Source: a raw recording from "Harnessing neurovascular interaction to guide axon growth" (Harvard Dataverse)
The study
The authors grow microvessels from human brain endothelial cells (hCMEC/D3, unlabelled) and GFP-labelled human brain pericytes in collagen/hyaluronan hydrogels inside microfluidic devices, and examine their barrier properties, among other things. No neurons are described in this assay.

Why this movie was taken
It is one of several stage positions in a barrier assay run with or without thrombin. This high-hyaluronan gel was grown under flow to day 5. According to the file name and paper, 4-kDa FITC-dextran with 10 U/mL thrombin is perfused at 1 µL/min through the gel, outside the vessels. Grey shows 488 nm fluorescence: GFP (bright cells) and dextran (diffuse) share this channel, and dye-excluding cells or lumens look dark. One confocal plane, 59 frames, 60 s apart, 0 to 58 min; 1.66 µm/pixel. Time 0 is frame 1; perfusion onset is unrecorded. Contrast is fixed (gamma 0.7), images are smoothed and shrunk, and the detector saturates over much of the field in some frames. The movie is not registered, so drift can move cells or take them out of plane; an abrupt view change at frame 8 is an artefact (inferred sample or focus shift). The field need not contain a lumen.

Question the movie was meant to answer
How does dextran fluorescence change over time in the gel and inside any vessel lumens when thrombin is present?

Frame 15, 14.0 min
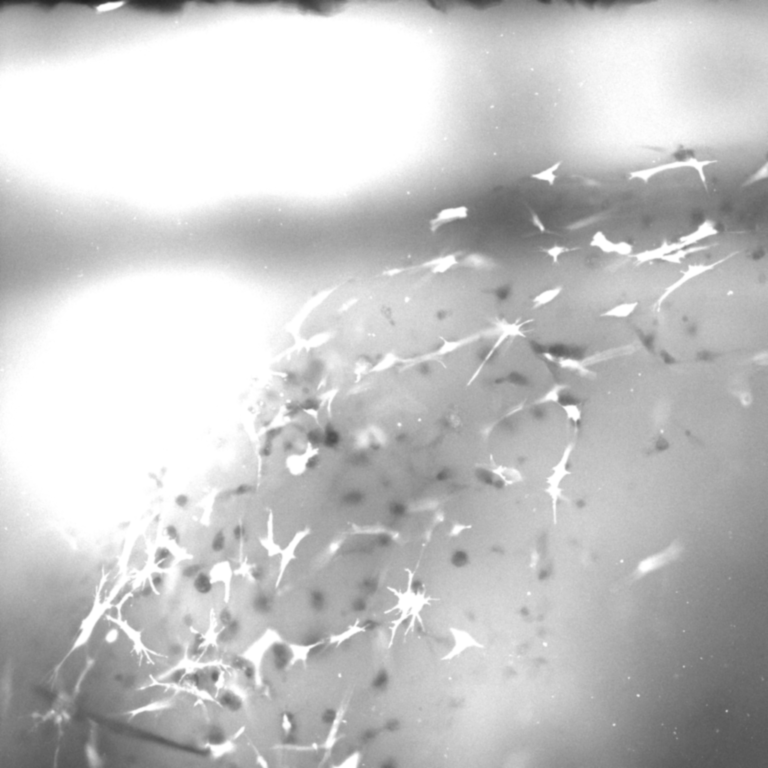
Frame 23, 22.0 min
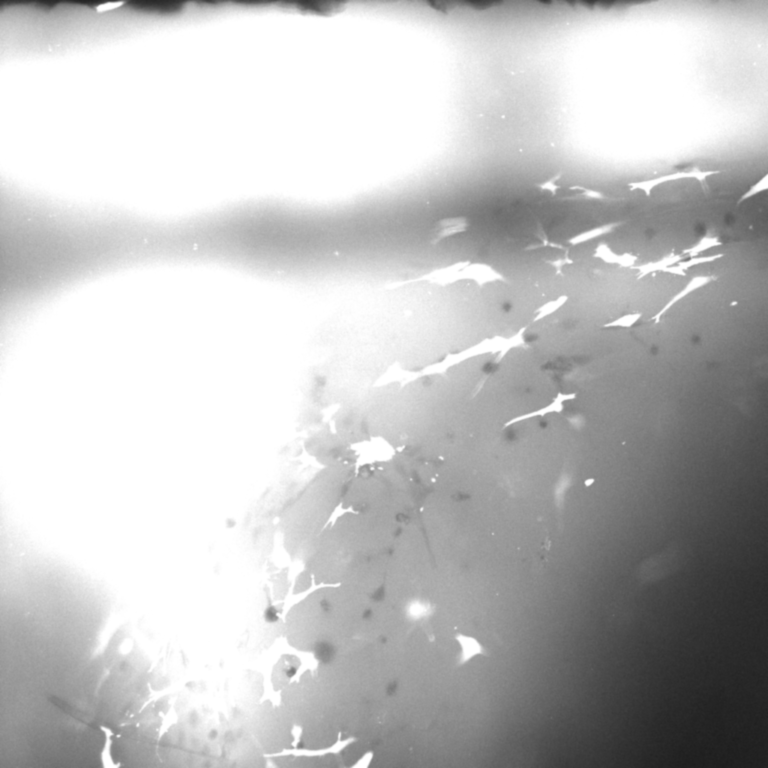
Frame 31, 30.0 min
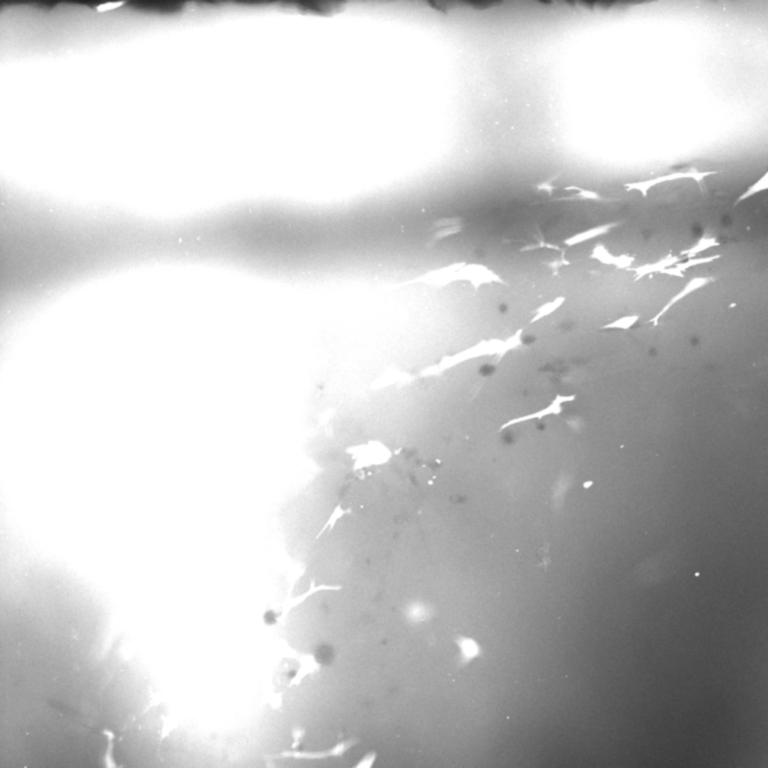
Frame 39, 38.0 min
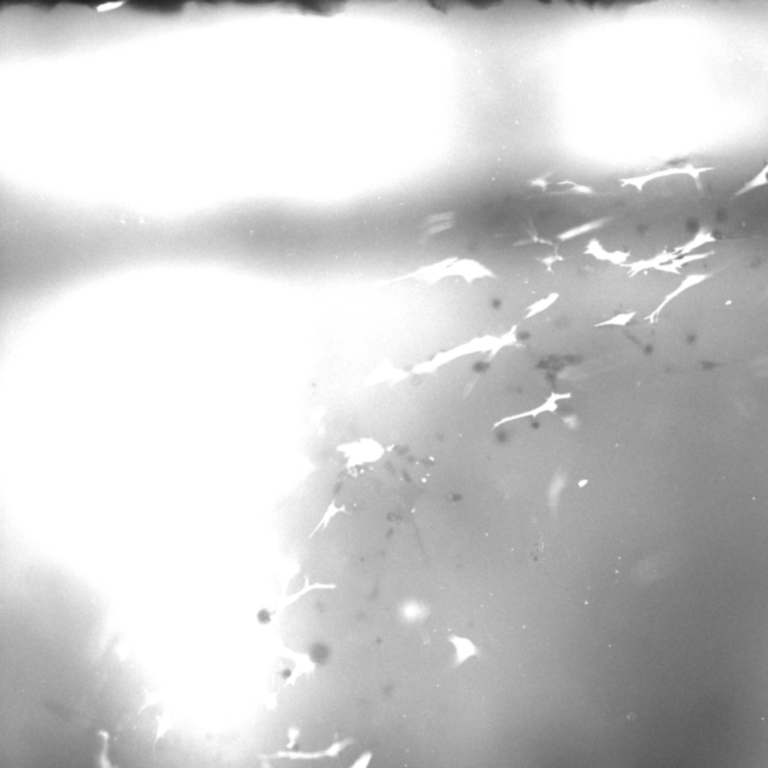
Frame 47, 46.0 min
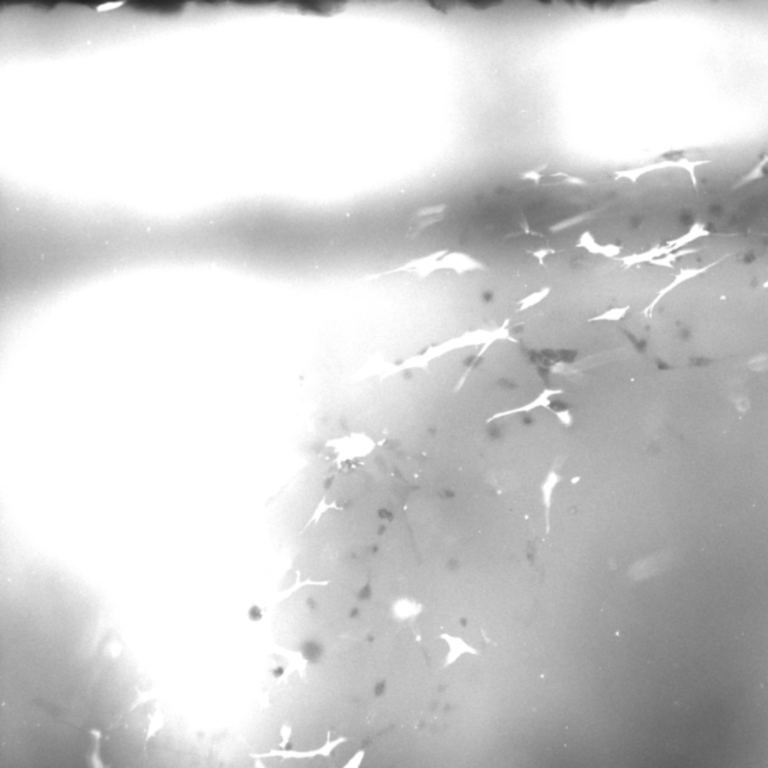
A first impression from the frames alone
The gel leaves the focal plane and retraces nearly the same path back. The frames show cells disappearing in one order and returning in roughly the reverse order. The view at 18-19 min resembles 44-48 min, 16 min resembles about 53 min, and 14 min resembles 56-58 min, with cell shapes and contacts conserved. Pericytes sharp in the lower-right gel at 0-6 min do not return, so recovery is incomplete. Inference: this is a largely reversible deformation or tilt of a cell-bearing matrix with a residual offset, as expected if a poroelastic gel is loaded and then relaxes. Slow focus drift alone would not explain why the channel-edge cell stays put. The retrace also gives matched planes that the study did not plan for.

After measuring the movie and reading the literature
Perfused cell-bearing gel shifts, then partly returns
During an hour of perfusion with dye and thrombin, a soft gel full of brain-vessel cells moved past the imaging plane for about 26 minutes, then crept back through many of the same views in reverse order, ending shifted sideways by tens of micrometres while the chamber wall stayed in place; why it moved is untested.

The cause of this movement is untested: there are no beads, z-stacks or pump log, and no matched no-thrombin gel. What is seen is narrower.

Cells left this plane in one order and came back in reverse. Similarity matrices show the turn near 25-28 min. With sideways shift allowed, 10 of 10 regions match their 58-min view to one at 8-15 min, correlation 0.62-0.83 against at most 0.24 for mirrored templates. All ten belong to one gel, and several re-image the same cells. In the upper-right gel the way back took about twice as long as the way out. The planes of the first 6 min never returned.

Gel or microscope? At matched views, 9 of 9 overlapping tiles are 20-51 um from their early position; the three least certain matches are among the largest, and one is at the search limit. Field02's wall ends within about 1 um by two methods. Field01's wall agrees by direct registration, but chained tracking there drifts about 11 um, probably because the glow grows. Focus drift alone would not shift matched cells sideways past a fixed wall. The wall says little about depth, and a wall cell's faint tail vanishes between frames 8 and 12, so some focus change is possible. The retrace is thus one of order, not of position. Regions differ in matching time, which suggests tilt or shear, but strain is not shown: an affine fit hardly improves on uniform shift in y.

Beyond this device, a low-hyaluronan thrombin gel also reverses its order of planes, but its 50-um sideways drift persists and no wall was available to exclude focus drift. A no-thrombin gel shows no reversal, yet it made little excursion to reverse. So the count is 2 of 2 thrombin devices and 0 of 1 without, too few and too unmatched to name thrombin.

Perfusion loading of a soft gel followed by slow recovery is the leading inference. It fits a slow start and a change of direction near the arrival of the dye front; it fits badly that a second dye jump at 49 min gives no new push. Transient contraction of the cells by thrombin, which is known in endothelial monolayers, remains open.

The paper's searched text does not mention gel movement. The nearest work opened is theory of flow-driven deformation of soft porous media. This is a new case of a known kind, and a caution that fixed-position dextran traces in these fields sample different tissue over time.

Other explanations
1. Focus or stage drift alone (about 0.07). For: all four fields turn together; thermal drift can overshoot; a vertical wall is a weak depth control and the wall cell's tail is lost at 8-12 min; field01's wall is contradicted by the chained tracker. Against: matched views are displaced sideways by 20-51 um while field02's wall stays within about 1 um by two methods. A focus contribution to the depth part remains open.
2. Thrombin-driven transient contraction of the embedded cells (about 0.18). For: transient thrombin tension in endothelium is stated in PMC9232152; reversal in 2 of 2 thrombin devices, 0 of 1 without. Against: motion is slow and under way before the bright front at 7 min, though faint haze rises at 2 min, so this is not decisive; gel, date, culture and magnification differ; the low-HA gel does not return sideways.
3. Sliding or partial detachment as a near-rigid body with tilt (about 0.15, may coexist with loading). For: most displacement is common. Against a pure in-plane slide: depth order and region-dependent match times.
4. Osmotic/HA swelling on medium change (about 0.1). Untested.
5. Repeated/spliced frames or saturation: rejected as cause of the reversal; the sequence is smooth and matched views are displaced. Saturation does hide much of the left gel.

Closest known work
Nearest opened: PMC5454344 (passages), theory of fluid injection into a soft poroelastic cylinder giving large deformation; same physics, but steady-state theory, no live gel and no out-and-back motion. PMC10539030 (passages): interstitial pressure and flow through poroelastic gels in microfluidic devices; same setting, no gel displacement in the passages read. PMC9232152 (passages): rapid transient thrombin contractility in endothelial monolayers; same agent, not a perfused 3D gel. Not opened: PMC2645409 (thrombin on myometrial-cell collagen lattices), PMC4909212 (deformation field of collagen gel), PMC10022679 (drift correction). Left as new: only the documented out-and-back excursion of a perfused vascular gel within a permeability assay, in one device with one weaker repeat. Searches were limited to 10.

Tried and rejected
Unshifted correlation gave only 0.0-0.3 after 50 min; the gel is displaced, and shift-tolerant matching recovered 0.62-0.83. Counting fields 02 and 05 as replicates rejected. A new push at the 49-min dye jump: not found. A specific strain: not claimed, affine fit weak in y. Chained tracking of field01's wall drifted -10.6 um, so chained gel values are treated as approximate. A larger script returned nothing; a sixth movie was refused. All analysis used smoothed, shrunk, gamma-adjusted 8-bit single planes: this could blur or hide cells and bias matching in saturated areas, but would not create an ordered reversal with a steady sideways offset. No projection or averaging in time was used. A single plane does turn depth motion into appearing and disappearing cells, so depth amplitude cannot be read.

